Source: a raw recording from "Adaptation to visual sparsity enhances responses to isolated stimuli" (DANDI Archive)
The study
The authors use two-photon imaging of genetically targeted neurons in the motion-vision pathways of living, head-fixed Drosophila to ask whether and how these neurons adapt to stimulus sparsity, that is, whether contrast changes are rare and isolated or dense.

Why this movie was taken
It is one of many recordings, across several cell types and flies, made while light and dark patterns were shown; it was not chosen for what it shows and may be uneventful. Mi1 neurons (ON-pathway medulla cells) express GCaMP6f (brighter = more calcium; genotype listed as +;UASGC6f;R19F01) in a female, 2-7 days old. One optic-lobe plane. Top: fluorescence, background-subtracted, fixed contrast. Bottom: difference from each pixel's clip median (grey none, white brighter, black dimmer), more heavily smoothed. First minute of 8 min: 195 frames, 0 to 59.69 s, about 0.31 s apart, each averaging 4 raw frames, so faster changes are blurred. Times assume 13 frames/s; the file also carries a conflicting rate of 3. Stimulus identity and times, and scale, are not recorded; the view may be rotated or mirrored. Speckle is photon noise, paired black and white edges may be tissue motion, and faint stripes stray light. Bleaching was not corrected; the authors' motion correction was already applied.

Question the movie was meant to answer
Does calcium in Mi1 neurons change during visual stimulation, and if so when, where and in which direction?

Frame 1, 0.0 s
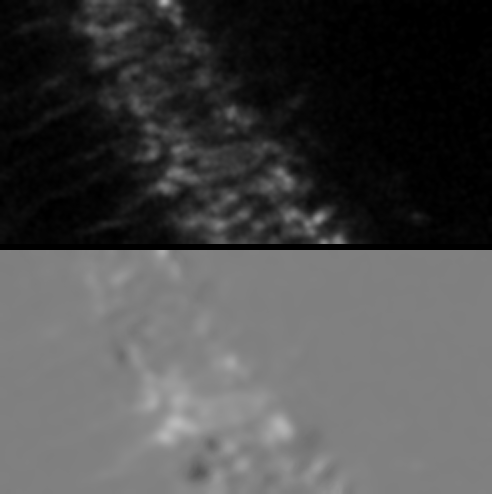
Mi1 neurons repeat once per visual column across the medulla, so together they map the fly's visual space. From other work, photoreceptors drive L1, which hyperpolarizes to light; L1's inhibitory glutamate input helps invert the sign, so Mi1 depolarizes at brightening, although parallel glutamate and GABA pathways also contribute (PMC6845231). Mi1 arborizes mainly in layers M1, M5 and M9-10, and probably excites the dendrites of T4 motion detectors in M10 through acetylcholine (PMC5435463). GCaMP6f reports the calcium that follows this depolarization. The experiment asks whether these responses depend on how often contrast changes arrive.

Here the Mi1 arbors form an oblique band of neuropil, with bright varicosities that probably mark synaptic branches. Thin, roughly parallel fibres enter from one side, probably Mi1 neurites running along their columns. Which layers these are, and which side is distal, cannot be settled from this plane.

Calcium is already uneven. One group of neighbouring arbors is above its one-minute median, with its strongest patches on opposite edges of the band and a weaker rise between them, as expected if whole columns are active together. A small adjacent spot is below median, and most other arbors are near it. This could be a local visual response, but one frame cannot show whether calcium is rising or falling, and the stimulus is unknown.

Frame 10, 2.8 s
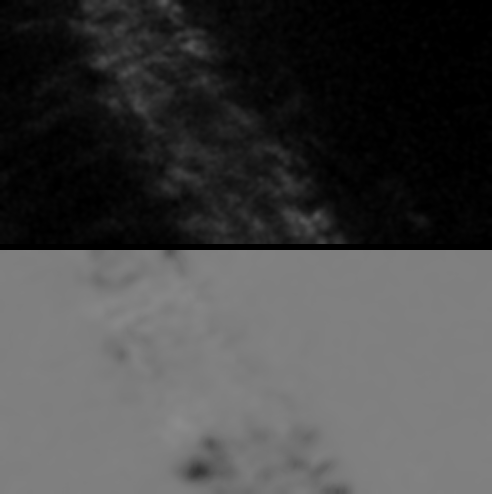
Mi1 arbors along the whole imaged band complete one brief calcium rise and then fall quiet. At 0.3 s calcium jumps everywhere at once: middle arbors on the entry edge go from about twice to nearly four times their median and far columns roughly double, so the activity was broader than the local group I described first. Calcium then drops steeply by 0.6-0.9 s and more slowly afterwards. By 2.8 s the initially active group is close to median and many other arbors are 10-40% below it. The adjacent low spot takes part too, rising briefly before sinking to its lowest level, about 70% below median.

Both edges of the band fade together, consistent with calcium clearing throughout columns as Mi1 depolarization ends. Pumps and exchangers probably remove the calcium, and GCaMP6f unbinding slows the visible tail. A shared, short ON drive, such as brightening over many columns, would explain a rise without any visible order along the band.

A small focus change may shape individual varicosities, but cannot produce a several-fold rise and fall along the whole band. Without stimulus times, this alone cannot be called a light response.

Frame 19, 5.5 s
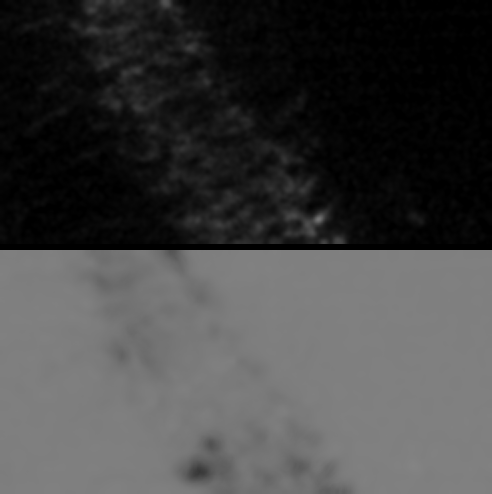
Mi1 neurons across the whole imaged band undergo a brief, shared calcium rise. Calcium is still at its quiet level at 3.4 s, climbs everywhere at 3.7 s and peaks together at 4.0 s, when arbors hold about two to four times their median and the entering neurites brighten too. It has fallen to roughly half that rise by 4.3 s and is near median by 4.6 s. By 4.9-5.5 s most arbors are well below median, and those at one end and in the middle are below their level before the rise.

Such broad synchrony probably reflects common ON drive, perhaps brightening over many columns at once, with Mi1 depolarization opening voltage-gated calcium channels. A brain-wide state change could also contribute. The dip afterwards could be a rebound, adaptation or inhibition at a following darkening. The arbors brighten largely in place while tissue outside the band stays dark, so movement or stray light is unlikely to explain it.

The persistently low spot joins in, nearly doubling its median level before falling again, so its arbors are quiet at rest but responsive. The new rise also makes bleaching a poor explanation for the earlier decline.

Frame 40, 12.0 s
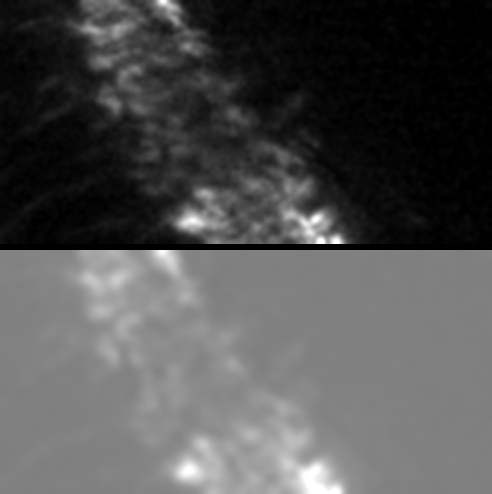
Mi1 columns now become active in sequence along the band, and calcium then settles on a raised plateau. At 6.8 s arbors at one end reach about three times their median across both edges, with the neurites entering beside them bright, while arbors at the other end stay at their low level. At 7.1 s the middle arbors and the entry edge of the other end surge, and at 7.4 s its outermost opposite-edge arbors peak as the first end falls. By 7.7-8.3 s both ends have dropped, but not back to the quiet level of 5.5 s. Calcium then climbs again in all columns and is well above median from 9.8 to 11.7 s; at 12.0 s the outermost opposite-edge arbors jump further.

Because Mi1 columns map visual space, this ordered recruitment within about 0.6 s suggests ON drive reaching different parts of the visual field in turn; a brain-wide state change or uniform focus shift explains it poorly. The later plateau could be sustained depolarization or repeated brief responses that the indicator merges.

The formerly low spot is now among the brightest, so its arbors were in a low phase of a large calcium swing. A sideways shift at 6.8 s distorts fine detail, not the sequence.

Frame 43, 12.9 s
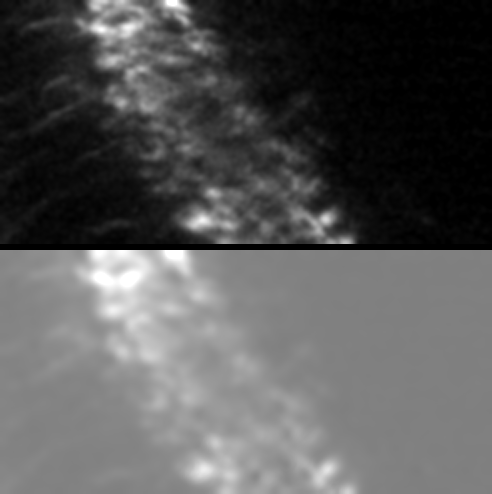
Mi1 columns at the two ends of the band fire in succession. The outermost opposite-edge arbors led at 12.0 s; by 12.3 s calcium surges through the rest of that end, filling arbors from edge to edge, while calcium at the opposite end sags slightly. By 12.6 s that first group has fallen sharply as arbors at the opposite end and middle rise to three to five times their median, along with their entering neurites. At 12.9 s the first group is back at or below its 12.0 s level and the middle is falling, but the entry edge of the opposite end still holds its peak and the neurites beside it are brightest.

Neighbouring parts of the visual field therefore probably received ON drive one after another, the whole band within about 0.6-0.9 s, from a moving pattern or from separate local brightenings. The order is the reverse of the 6.8-7.4 s sequence. The tissue shifts slightly sideways, but this cannot produce opposite changes at the two ends.

The rapid fall shows that GCaMP6f can resolve pauses here, so the earlier plateau required sustained or closely repeated drive. A short process beyond the opposite edge brightens with the first group, possibly a Mi1 neurite continuing along its column.

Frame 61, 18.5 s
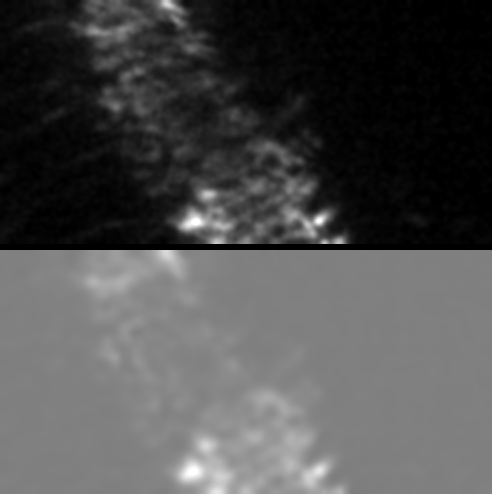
Mi1 calcium stays on a raised plateau along the band, with the two ends varying separately. At the end that fired second, calcium drops steeply by 13.8 s, and the entering neurites beside it dim. The end that fired first stays about twice its median or more from 13.8 to 18.5 s, easing only slightly, and its elevation spans both edges of the band. Between them, arbors decline slowly but remain about 35-40% above median, leaving a fairly clear border.

The second end does not stay quiet: its outermost arbors climb again from 14.2 s to nearly three times median at 15.7-16.6 s, then fall by 18.5 s while the other end holds. Such independence favours local ON drive over a shared state change. The persistent elevation may reflect sustained or closely repeated input; in other recordings, Mi1's response to a maintained light step decays within 2 s but leaves a plateau (PMC6845231), so steady brightness is possible as well, and the stimulus is unknown.

Varying sharpness and slight drift may alter some local brightness, but cannot account for the slow, regionally different changes.

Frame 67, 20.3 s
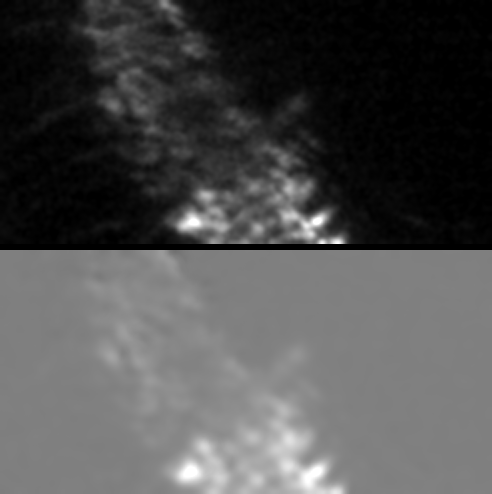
A wave-like handover of activity crosses the Mi1 columns, now in the reverse order to the 12.3-12.9 s sequence. The end that fired second then now leads: its calcium builds from 18.8 s and surges at 19.4 s across both edges, with neighbouring neurites brightening too. The other end sags slightly over the same period, mainly along the opposite edge, then rises at 19.7 s as the leading end falls. By 20.3 s the leading arbors are only slightly above median, while the late group stays high.

Because the order reversed, a fixed delay between columns is an unlikely cause; ON drive probably reached these parts of the visual field in a different order, through a moving pattern or separate brightenings. The late group's dip and recovery support renewed input over one maintained depolarization.

The short process beyond the opposite edge again brightens with this group and its neighbours, supporting a shared-column link. Sharpness varies, but a uniform focus shift could not produce opposite changes at the two ends.

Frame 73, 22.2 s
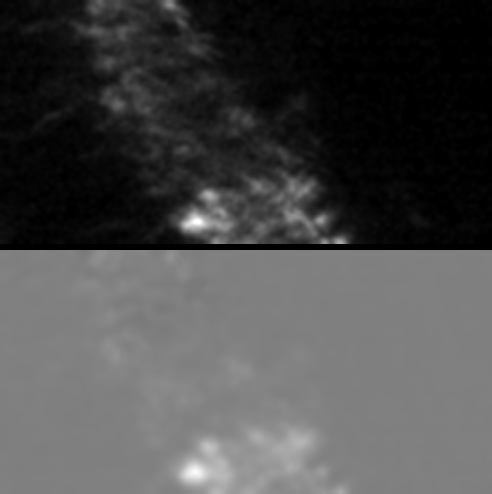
Mi1 calcium is clearing after the handover, without any new surge. The arbors that led are near median by 21.2-21.5 s and stay there, so their drive has probably ended. In the late group calcium drops most between 20.3 and 21.2 s, then levels off well above median through 22.2 s. GCaMP6f has already reported much faster falls in these arbors, so this plateau is probably not just indicator lag; residual or repeated ON drive, or slow calcium clearance, could hold it up.

The decline is uneven within the late group. The cluster on the edge where neurites enter stays brightest, while arbors along the opposite edge lose more, as they did in the earlier dip. The two edges probably sample different medulla layers, so Mi1 compartments may differ in calcium entry or removal, though an oblique plane could instead cut different columns.

The short process beyond the opposite edge fades too; its faint return at 21.8 s coincides with generally sharper arbors, so focus may explain that.

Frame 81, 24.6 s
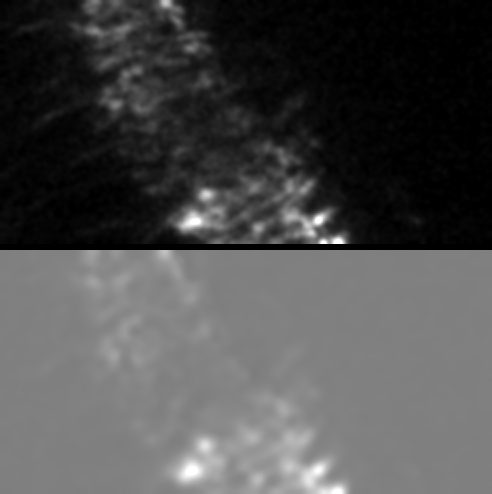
Mi1 columns in the late group keep their calcium elevated until a new response begins. The cluster on the edge where neurites enter holds nearly steady at about twice its median, as it has for most of the time since about 10 s, while arbors on the opposite edge lose calcium unevenly, reaching their weakest around 24.3 s. This suggests that the two edges clear calcium differently, or that the entry-side cluster still receives drive. Far-end arbors rise slightly at 23.1-23.4 s and ease again.

At 24.6 s the opposite-edge arbors brighten abruptly, from about a quarter above median to more than double it, and those at the far end of the band rise modestly. Varicosities and neurites sharpen at the same moment, as they did at 23.7 s, so focus explains some of this. The opposite edge is nevertheless far brighter than in that similarly sharp frame, so a new calcium rise is probably starting; one frame cannot confirm it.

Fine parallel processes now visible crossing the late group run roughly in line with the entering neurites, supporting the view that Mi1 columns link both edges.

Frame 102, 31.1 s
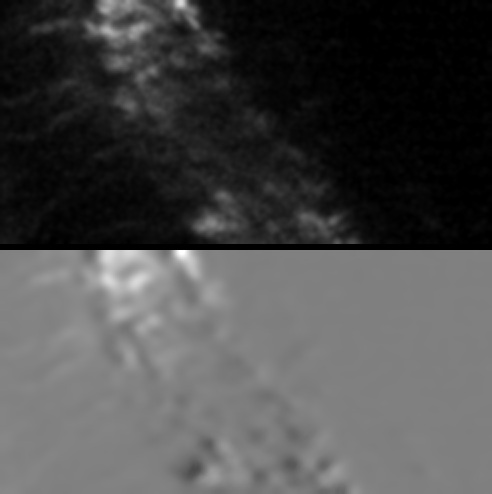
Mi1 activity sweeps from the late group to the far end, the columns then rest for several seconds, and a new response starts at the far end. The opposite-edge rise at 24.6 s was the onset: at 24.9 s calcium climbs further in the late group, including its entry-side cluster, and spreads through the middle arbors and the short process. At 25.2 s the far end surges to about three times its median across both edges while the late group falls, and by 25.8 s only modest elevation remains. This is the order seen at 12.0-12.9 s.

The entry-side cluster then holds about 40% above median until 28.6 s and nears median around 30.5 s, while the other late-group arbors are already there. GCaMP6f has followed faster falls here, so waning drive, adaptation or slow local calcium clearance probably shaped this tail.

At 31.1 s calcium surges in the far-end columns on both edges, and neurites entering beside them brighten, while the late group stays low. This favours local ON drive to that part of the visual field. The tissue has shifted sideways, creating paired bright and dark edges and most of the late group's apparent dimming, but displacement alone cannot explain the far-end surge.

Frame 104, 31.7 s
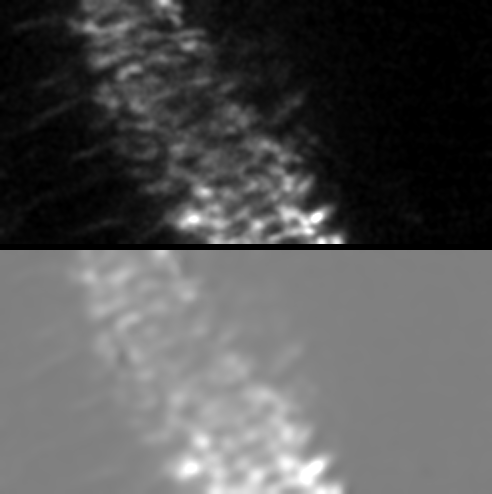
Mi1 activity sweeps along the band from the far end into the late group, repeating the order of the 19.4-19.7 s handover more clearly. At 31.4 s calcium climbs further at the far end and spreads through the middle arbors to the late group's entry-side cluster, while its outermost opposite-edge arbors remain below median. By 31.7 s those arbors surge across both edges as the far end falls to about a third of its peak rise.

Recruitment of the middle columns in between favours an ON edge or other pattern moving across visual space, though ordered separate brightenings remain possible. The fast far-end fall suggests brief drive there.

The entry-side cluster leading the opposite edge revives a simpler reading of their earlier differences: because neurites cross the band obliquely, those sites may belong to different columns receiving input at different times, rather than to layers with different calcium clearance. Sharper focus and a sideways shift at 31.7 s exaggerate individual varicosities and the short process, but not the sequence.

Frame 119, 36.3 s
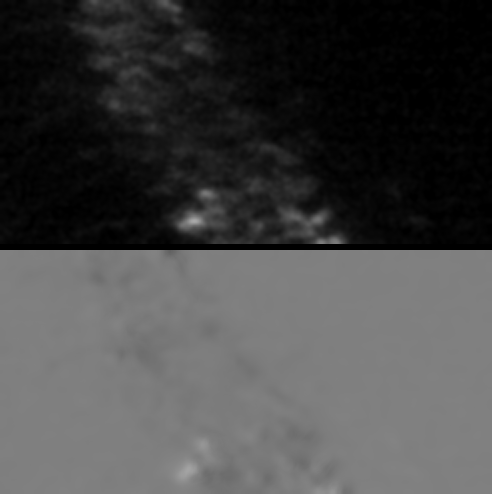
Mi1 calcium clears rapidly along the whole band, and the columns then stay quiet for several seconds. By 32.6 s, within a second of the surge, both ends are close to median and the neurites and short process have faded. Activity stays low through 35.7 s with no handover, so strong ON drive has probably paused, whether through darkness, a static scene or adaptation.

The entry-side cluster falls as promptly as its neighbours, from a higher peak than the plateau that ended near 30 s. This weakens my earlier suggestion of slow local calcium clearance; sustained or repeated input more likely held that plateau.

The cluster rises slightly around 33.8 s, eases by 35.7 s, and brightens modestly again at 36.3 s, as does a small spot at the outermost opposite edge, while most arbors sit at or just below median. This may be weak drive to a few columns, but its small size leaves room for a focus or position change.

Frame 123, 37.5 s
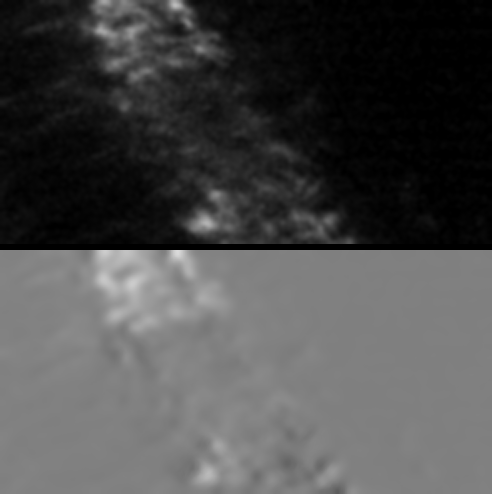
Mi1 activity sweeps along the band from the late group to the far end, the order seen at 12.3-12.9 s and the reverse of 31.1-31.7 s. At 36.6 s calcium surges in the late group, most strongly at its outermost opposite edge. By 36.9 s it fills the entry-side cluster and middle arbors, with the short process and adjacent neurites brightening too. Far-end calcium meanwhile sinks to about 30% below median, its outermost arbors lowest, before that end surges across both edges at 37.2 s as the late group falls. By 37.5 s the far end is declining but still elevated.

The opposite edge now leads the entry-side cluster, whereas it lagged at 31.4-31.7 s. A fixed difference in layer kinetics would not reverse, so these sites probably belong to different columns cut obliquely. Successive recruitment fits an ON pattern crossing visual space in the opposite direction, though ordered separate brightenings remain possible. The far-end dip ahead of the wave could come from a dark leading edge or from lateral inhibition between columns.

The small outermost rise at 36.3 s was probably this wave's onset. A sideways shift at 37.5 s distorts the late group's residual signal.

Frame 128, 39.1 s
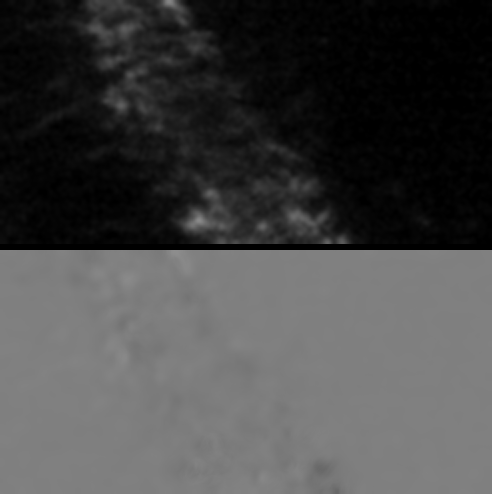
Mi1 calcium clears quickly behind the sweep, while a narrow group of columns returns to a low level and then recovers. Calcium at the far end falls most between 37.2 and 37.8 s and is near median by 38.2 s, when the late group's entry-side cluster has also settled, so the strong drive was brief.

Next to the far end, arbors forming a strip across the band stand 30-40% below median at 37.8-38.2 s, on both edges. They lift from 38.5 s, and by 39.1 s those on the entry edge are close to median, while the opposite edge lags. The strip runs roughly in line with the entering neurites, supporting columns cut obliquely.

These arbors had already sunk almost as low by 36.6 s, before the wave reached them, and they are no lower than in the quiet period at 5.5 s. The low therefore looks like a return to rest followed by a small recovery, rather than a new inhibition left by the sweep. Local darkening remains possible, because L1 activation does lower Mi1 calcium in other work (PMC6079023). Persistence through changes in sharpness argues against a focus artefact.

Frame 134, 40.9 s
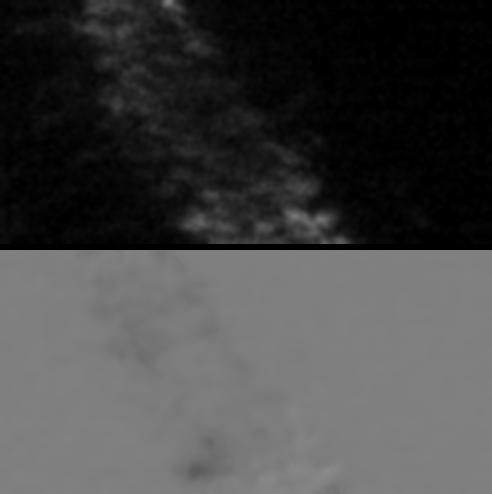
Mi1 calcium stays low overall, but columns at the two ends drift in different directions without a sweep. Far-end arbors rise slightly at 39.4-39.7 s, then slip below median from 40.3 s. The neighbouring arbors that had recovered sink again, so that recovery was brief. In the late group, the entry-side cluster falls gradually and is about 30% below median by 40.9 s. Opposite-edge arbors instead lift slightly to about their median at 40.3-40.6 s, then ease.

This split within the late group fits the view that its two edges belong to different columns, here with different changes in drive. The cluster's fall does not require active inhibition: in the first seconds it rested about 60% below the median that its long plateau later raised, so it is probably still returning toward rest as tonic drive wanes. Local darkening acting through L1 cannot be excluded. Softer focus at 40.9 s exaggerates the cluster's dimming, but it was already low in the sharper 40.6 s frame. Whether the small opposite-edge rise begins another sweep, as at 36.3 s, is unclear.

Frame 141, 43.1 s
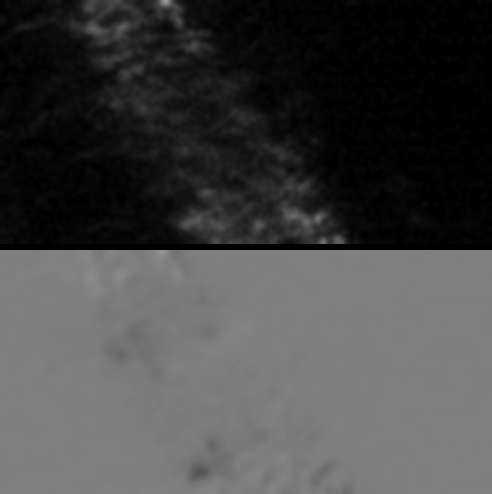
Mi1 columns stay at low calcium with no sweep, so the small opposite-edge rise in the late group was a local event rather than a wave's onset, unlike the one at 36.3 s. Those arbors reach only about 10% above median near 41.2-41.5 s, with the middle of the group slightly raised, then ease to 10-15% below it by 42.5-43.1 s. Focus sharpens at 41.5 s and adds to the peak, but the arbors were already up at 41.2 s and are weaker in the similarly sharp 42.5 s frame, so part of the rise and fall is probably calcium. Weak or brief ON drive to a few columns would suffice.

The entry-side cluster and the strip beside the far end remain below median throughout. The cluster, at 15-30% below, is still well above its level in the first seconds, and the strip, at 30-38% below, is near its own. Such lows therefore fit columns settling back to rest as earlier drive fades, without needing sustained darkening. The far end stays near or slightly below median, with no clear new response by 43.1 s.

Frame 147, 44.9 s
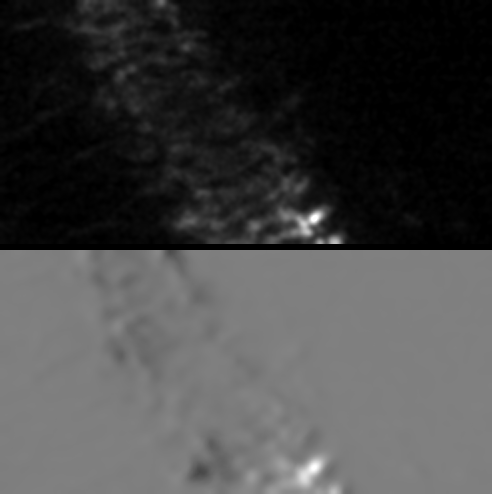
Mi1 activity sweeps again from the far end into the late group, the order seen at 31.1-31.7 s. Far-end calcium lifts at 43.4 s and surges across both edges at 43.7 s. By 44.0 s the outermost far-end arbors are falling as middle and late-group arbors rise. Activity then narrows toward the late group's opposite edge, and its outermost arbors peak at about 44.6 s, when most other columns are near or below median.

These outermost arbors led the 36.6 s sweep and now finish this one, while the entry-side cluster rises only modestly around 44.0 s and sinks below median again. Reversal along the same order supports obliquely cut columns crossed by ON drive travelling in opposite directions, though ordered separate brightenings remain possible. Sharper focus at 44.0 s may inflate the mid-band rise, and a sideways shift by 44.9 s exaggerates the far end's dark edges.

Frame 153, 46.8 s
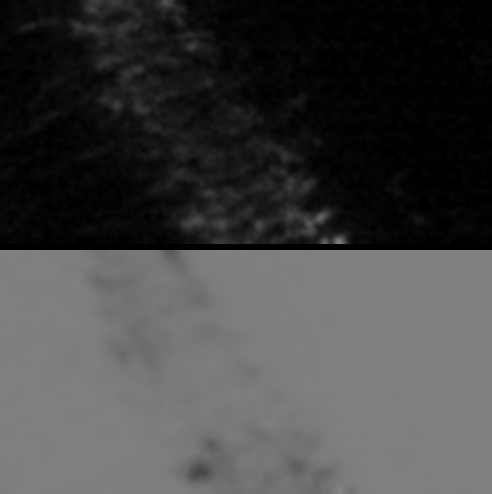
Mi1 calcium clears from the last active columns, and the whole band returns to a quiet state, as it did after the earlier sweeps. In the late group's outermost opposite-edge arbors, most of the fall comes by 45.2 s and the rest is slower, consistent with brief ON drive followed by calcium removal and GCaMP6f unbinding. By 46.8 s focus is sharp, yet these arbors are about a third below median, so calcium really has fallen. A faint opposite-edge rise at 46.2 s lasts one frame and is not a clear response.

The entry-side cluster is about half its median and the far end 35-45% below. I earlier allowed for darkening or lost tonic drive in such lows, but these are close to the levels the same arbors held in the quiet seconds before 6.8 s, and the cluster is still slightly above its own. The long plateau raised the medians, so the band is simply back at rest; neither active inhibition by L1 nor progressive bleaching is needed.

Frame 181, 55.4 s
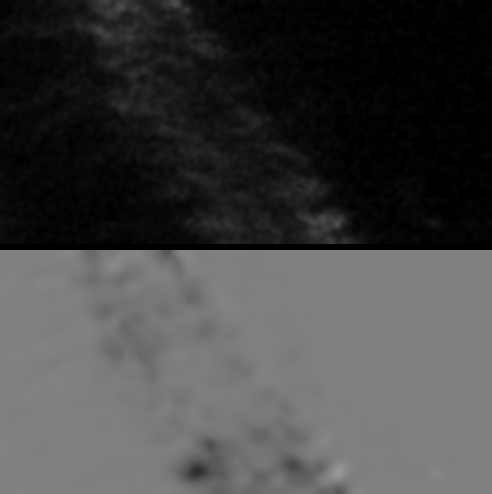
Mi1 activity sweeps along the band from the late group to the far end, then the whole band stays quiet for about five seconds. Calcium first rises in the late group's outermost opposite-edge arbors at 48.9 s. At 49.2 s it nearly doubles along that edge and reaches the short process, while the far end is still low. By 49.5 s the middle arbors and the far end rise as the late group falls, and at 49.8 s the far end and the neurites entering beside it remain active when the late group is near or below median. By 50.5 s calcium has fallen everywhere, so the drive was short.

This is the order seen at 24.6-25.5 and 36.6-37.5 s, consistent with ON drive crossing visual space in that direction. The entry-side cluster only returns to about its median at 49.5 s, so its response is weak this time.

From 51.1 to 54.8 s the same arbors sit at nearly constant lows, close to their level in the first quiet seconds. This supports rest below an activity-raised median over active L1 inhibition, though sustained darkness remains possible. At 55.4 s a sideways shift with softer focus explains the paired bright and dark edges; no new response is evident.

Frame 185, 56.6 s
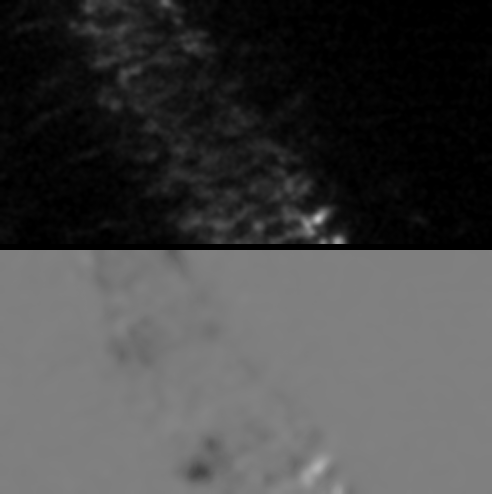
Mi1 activity sweeps from the far end into the late group, ending about five seconds of quiet and repeating the order seen at 43.4-44.6 s. At 55.7 s calcium surges across both edges of the far end and its entering neurites, while the late group remains below median. By 56.0 s the far end is falling as middle and late-group arbors rise on both edges. At 56.3 s activity narrows to the outermost opposite-edge arbors, which peak then and still hold some calcium at 56.6 s. Focus softens at 56.0 s, but this cannot explain the changing location.

This is probably brief ON drive crossing visual space, or ordered local brightenings. The entry-side cluster peaks at 56.0 s, is near median at 56.3 s and is back at its low by 56.9 s, so its columns were resting but excitable, without needing sustained L1 inhibition. The lag of about 0.6 s between the far end and the outermost late-group arbors matches earlier sweeps in this direction; the 49 s response ran the other way.

